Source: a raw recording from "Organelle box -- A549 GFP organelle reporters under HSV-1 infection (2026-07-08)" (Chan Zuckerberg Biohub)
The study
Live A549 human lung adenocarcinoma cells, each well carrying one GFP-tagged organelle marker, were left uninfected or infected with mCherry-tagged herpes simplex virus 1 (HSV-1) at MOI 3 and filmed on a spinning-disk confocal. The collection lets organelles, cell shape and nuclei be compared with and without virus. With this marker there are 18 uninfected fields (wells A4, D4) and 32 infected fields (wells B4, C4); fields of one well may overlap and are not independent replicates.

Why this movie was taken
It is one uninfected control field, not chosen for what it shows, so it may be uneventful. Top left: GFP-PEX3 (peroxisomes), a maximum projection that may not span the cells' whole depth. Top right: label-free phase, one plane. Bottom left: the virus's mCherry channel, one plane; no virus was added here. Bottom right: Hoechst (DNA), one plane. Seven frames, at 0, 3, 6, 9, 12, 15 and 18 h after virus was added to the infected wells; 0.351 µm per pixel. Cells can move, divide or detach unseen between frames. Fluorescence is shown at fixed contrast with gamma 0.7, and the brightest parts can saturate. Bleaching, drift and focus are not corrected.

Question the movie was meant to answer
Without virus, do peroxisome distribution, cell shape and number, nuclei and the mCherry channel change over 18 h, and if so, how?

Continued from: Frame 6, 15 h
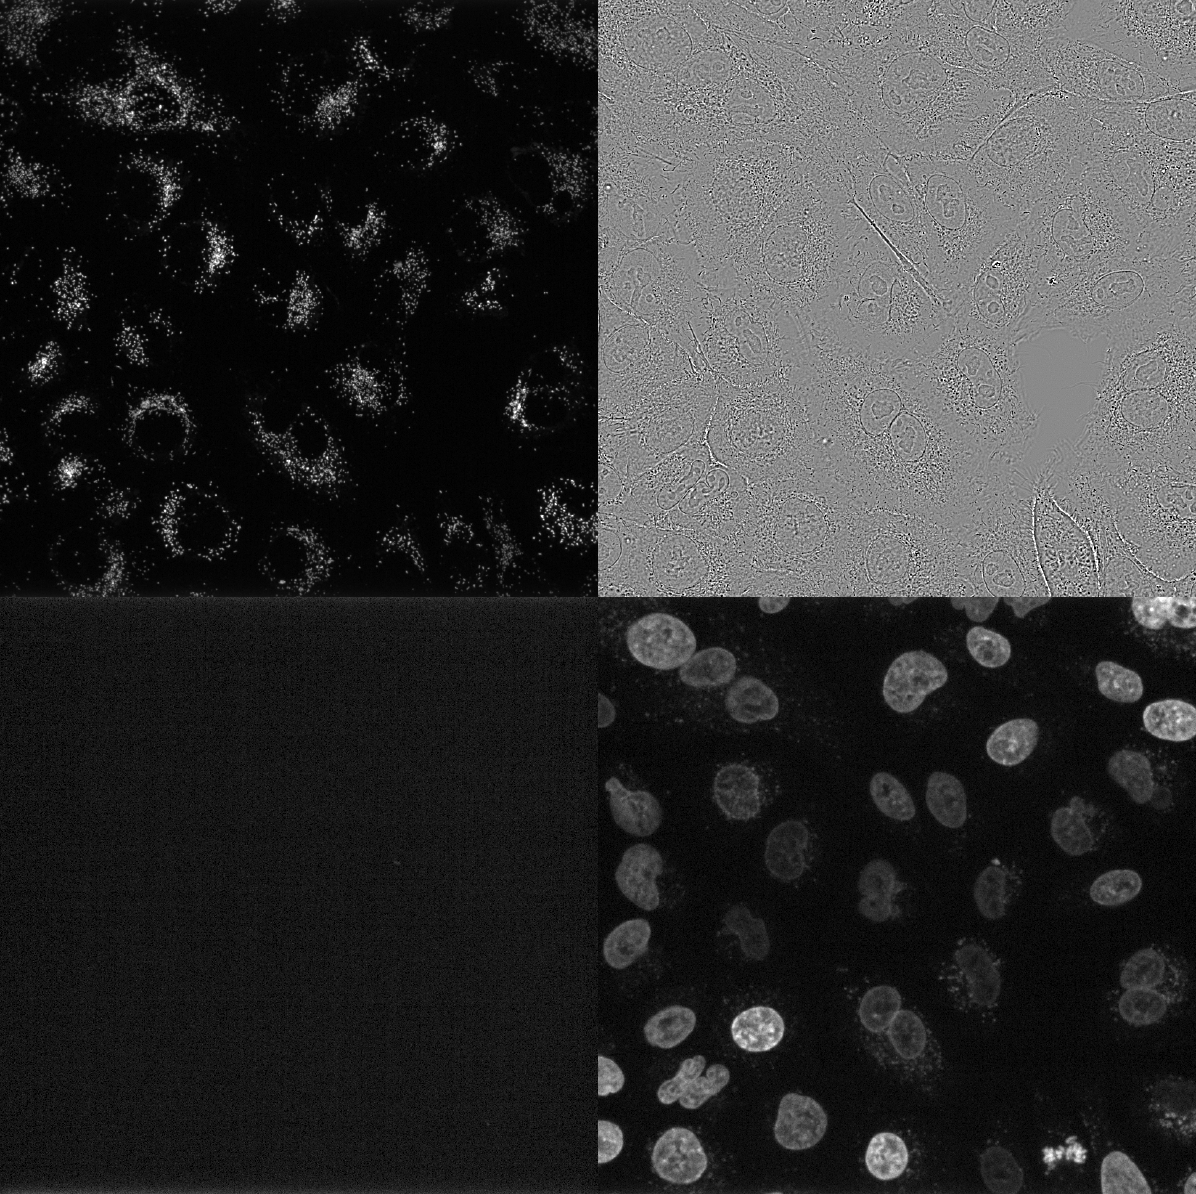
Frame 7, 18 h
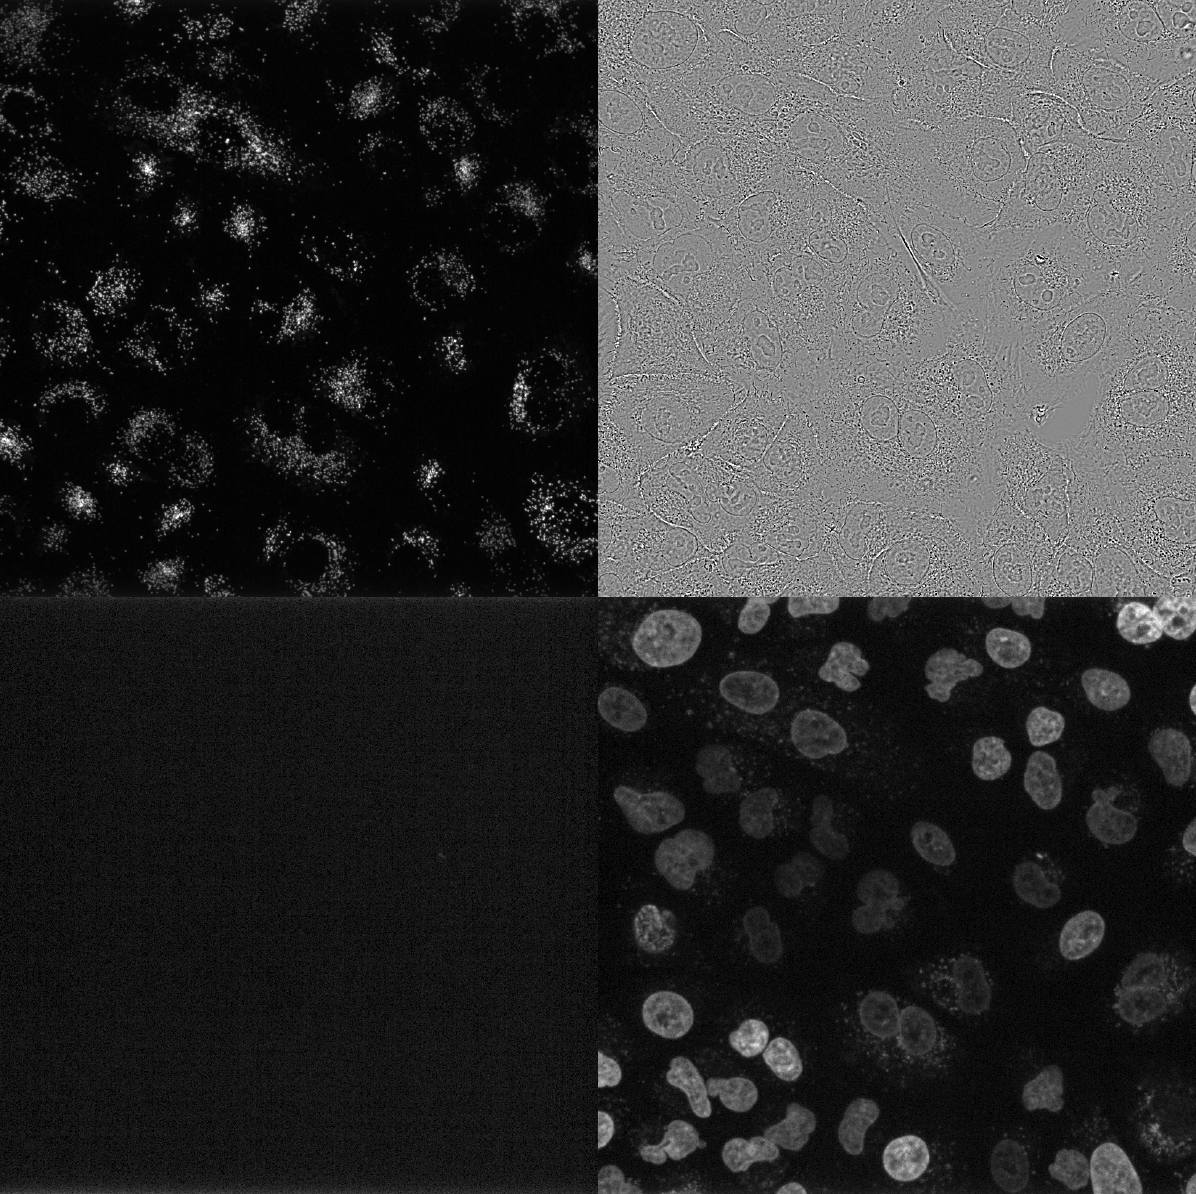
The culture has gone through a burst of division, each probably completed unseen between frames. At the lower edge, two angular nuclei about 29 µm apart replace the prometaphase cell, and its flank has respread into the gap. A bright round nucleus left of the central binucleate cell has become a matched small pair about 14 µm apart, each with half its Hoechst signal, and its peroxisome ring has split into two patches. In the upper sheet, two deeply lobed nuclei, again with half the signal each, have probably replaced the large bean-shaped one, further linking lobing to mitotic exit. Near the lower left, two large nuclei have given way to four small lobed ones, and an oval in the upper sheet to two small smooth ones. Dim nuclei at left also multiplied, though crowding prevents firm pairing. Many new small cells hold peroxisomes in compact clusters, as expected once interphase microtubules reform.

One cell crawled about 21 µm into the gap, nearly sealing it. The binucleate cells persist, but the two nuclei of the upper one have moved apart to about 28 µm. mCherry shows only the autofluorescent granule.

Thus, without virus, this field becomes denser, and its latest divisions leave many small and often lobed nuclei beside larger, older ones. Peroxisomes stay punctate but regroup with division and migration, so none of these changes alone indicates infection.

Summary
Uninfected A549 cells crawl, divide and seal a monolayer, and their peroxisomes reorganise with them. At 0 h the culture was subconfluent, with GFP-PEX3 puncta clustered beside or around nuclei, probably where microtubules converge. Cells advanced into open substrate, probably by actin-driven lamellipodia, and the uncovered area fell steadily from about 27% of the field at 0 h to 9% at 9 h and under 1% at 18 h.

Cycling continued throughout. A cell was in late anaphase or telophase at 6 h, another had a metaphase-like plate at 9 h, and a third was probably in prometaphase at 15 h. Matched nuclear pairs at 3, 12, 15 and 18 h suggest further divisions between frames, with a burst from 15 to 18 h in which several large nuclei were replaced by pairs holding about half the Hoechst signal each. The telophase cell held sparse, scattered peroxisomes, whereas likely daughters had compact clusters, consistent with inheritance of existing peroxisomes and regrouping once interphase microtubules reform. In cells migrating beside the gap at 9–18 h peroxisomes lay ahead of the nucleus, perhaps with the centrosome. The tracked binucleate cells survived without a seen division.

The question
Yes for peroxisome placement, cell shape, number and nuclei; no for viral mCherry. Peroxisomes stay punctate but shift between rings, caps, strands and compact clusters (0, 6, 9, 15, 18 h). Visible nuclei rise from roughly 30 to 55, through division and perhaps entry from outside, while cells pack together. Nuclei do not shrink steadily: median area is about 210 µm² through 9 h, rises to about 250 µm² at 15 h and falls to about 220 µm² at 18 h as small daughters appear. Lobed nuclei exist from 0 h. The mCherry background stays flat, with no cell-shaped signal; its clearest speck, present from 0 h, is an autofluorescent granule carried in one cell.

The movie answers clearly for this field, but only partly for the control condition: it is one field, sampled every 3 h, without peroxisome counts. Two other uninfected fields, one from another well, also gain nuclei and lose open substrate, keep peroxisomes punctate and show no mCherry rise. This movie alone cannot show how infection differs.

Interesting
1. Several likely daughters have deeply lobed nuclei (15 and 18 h), though other small pairs at 18 h are smooth, and some mothers were already bean-shaped. Lobing may follow faulty segregation or uneven nuclear envelope reassembly, perhaps worsened by Hoechst and light; in other cell lines Hoechst slows proliferation above low nanomolar doses [PMC11468280]. Moderate confidence in the association, low in the cause. Test: image H2B and lamin every few minutes, with and without Hoechst.

2. Three binucleate cells persist while neighbours divide; in the upper one the nuclei were about 15 µm apart at 9 h, 18 µm at 15 h and 28 µm at 18 h. They may be arrested after failed cytokinesis, but 18 h is too short to be sure. Low confidence in arrest. Test: a FUCCI reporter, p21 staining and p53 knockdown.

3. Cytoplasmic puncta in the Hoechst channel surround many nuclei, often dim ones. Per cell-covered area they more than triple by 9 h and stay high to 18 h, and they rise in the two other uninfected fields too, so they build up during culture or imaging without virus. They could be lysosomal dye, autofluorescence or mitochondrial DNA, and the nuclear dimness could reflect dye efflux or focus. High confidence in the rise, low in the identity. Test: unstained and unilluminated controls, LysoTracker, anti-DNA staining, z-stacks and ABCG2 inhibition.

